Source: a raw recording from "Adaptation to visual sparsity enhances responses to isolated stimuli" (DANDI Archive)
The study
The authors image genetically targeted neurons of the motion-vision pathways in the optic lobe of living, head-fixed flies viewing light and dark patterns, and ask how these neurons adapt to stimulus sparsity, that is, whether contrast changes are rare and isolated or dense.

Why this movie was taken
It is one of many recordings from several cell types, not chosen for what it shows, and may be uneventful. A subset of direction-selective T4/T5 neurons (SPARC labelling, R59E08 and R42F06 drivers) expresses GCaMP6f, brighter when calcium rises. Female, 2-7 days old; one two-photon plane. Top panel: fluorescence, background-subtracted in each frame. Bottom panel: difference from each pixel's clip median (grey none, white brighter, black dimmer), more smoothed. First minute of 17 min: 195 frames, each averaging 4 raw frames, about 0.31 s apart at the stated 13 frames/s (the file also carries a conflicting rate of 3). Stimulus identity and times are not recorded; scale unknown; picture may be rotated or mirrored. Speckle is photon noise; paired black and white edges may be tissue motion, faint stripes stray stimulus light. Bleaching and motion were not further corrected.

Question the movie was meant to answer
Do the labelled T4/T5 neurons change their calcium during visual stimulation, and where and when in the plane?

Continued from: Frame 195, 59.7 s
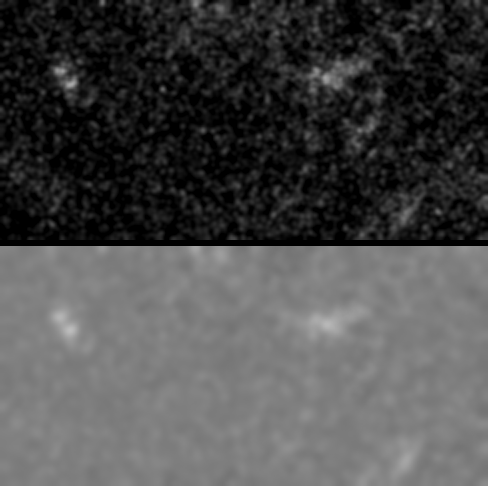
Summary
T4 and T5 neurons compute local motion direction. From other work, each compares timed inputs from neighbouring points in visual space and sends the result to a lobula plate layer. With sparse labelling, GCaMP6f reports calcium in a few cells at a time.

Here the labelled processes rest near the noise level, with brief local rises grouped into bouts at about 8–15, 24–27, 32.6–37, 45–50.5 and 57–60 s. The same few structures recur. A branched arbor and its curved fibre respond at 8–10, 33.5 and 57–59 s. A loop of beads responds at 25.2, 46.2 and 49.2 s, and an edge arbor at 26.2 and 45.2 s. A strip across the plane responds at 11.4 s, weakly at 35.7 s and again at 59.7 s. A separate process is strong only at 34.5 s. Many signals halve in about half a second, close to the 0.4 s reported for GCaMP6f in fly nerve terminals (PMC4846379), as expected when calcium entry stops and calcium is cleared. This also favours the stated 13 frames/s over 3.

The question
Yes for calcium, and probably for visual drive. Labelled processes change calcium strongly, locally and repeatedly, with layouts that return, which favours calcium over movement. The strongest sites lie in one part of the plane, while much of the rest stays quiet. Stimulus times are absent, but another fly with the same labelling, also imaged from the start of an equally long recording, is active in nearly the same windows (correlation 0.47 with no time shift). A T4/T5 clip starting a minute into its recording and an Mi1 recording of another length show no such match. A shared stimulus schedule explains this best. The movie cannot show direction selectivity, distinguish T4 from T5, or test adaptation, partly because bright signals are clipped.

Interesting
1. Activity patterns repeat after about 24 s: the arbor near 9, 34 and 58 s, the loop at 25.2 and 49.2 s, the strip at 11.4, 35.7 and 59.7 s. In the other fly a fibre responds near 9.5, 34 and 58 s as well. A repeating stimulus sequence is likely, though not every response repeats. Confidence is moderate to high; stimulus logs would settle it.

2. The loop led the edge arbor by about a second at 25–26 s but followed it at 45–46 s, when the loop's response was weaker. Motion in opposite directions across two receptive fields could do this. Confidence is low, with one case each way; averaging over the 17 minutes by stimulus direction would test it.

3. The inner curved line rises with the arbor in all three bouts and joins it through a visible stalk at 9–10 s, so it probably includes that cell's fibre. Confidence is moderate, because the line also brightened near 48 s without the arbor and other fibres run beside it. A volume scan would show continuity.

4. Weak signal at the arbor outlasted expected GCaMP6f decay, from about 37 to 50 s. Weak continued input, slow clearance or focus drift could explain it; confidence is low. Unclipped, motion-corrected traces and a calcium-insensitive marker would help separate these.

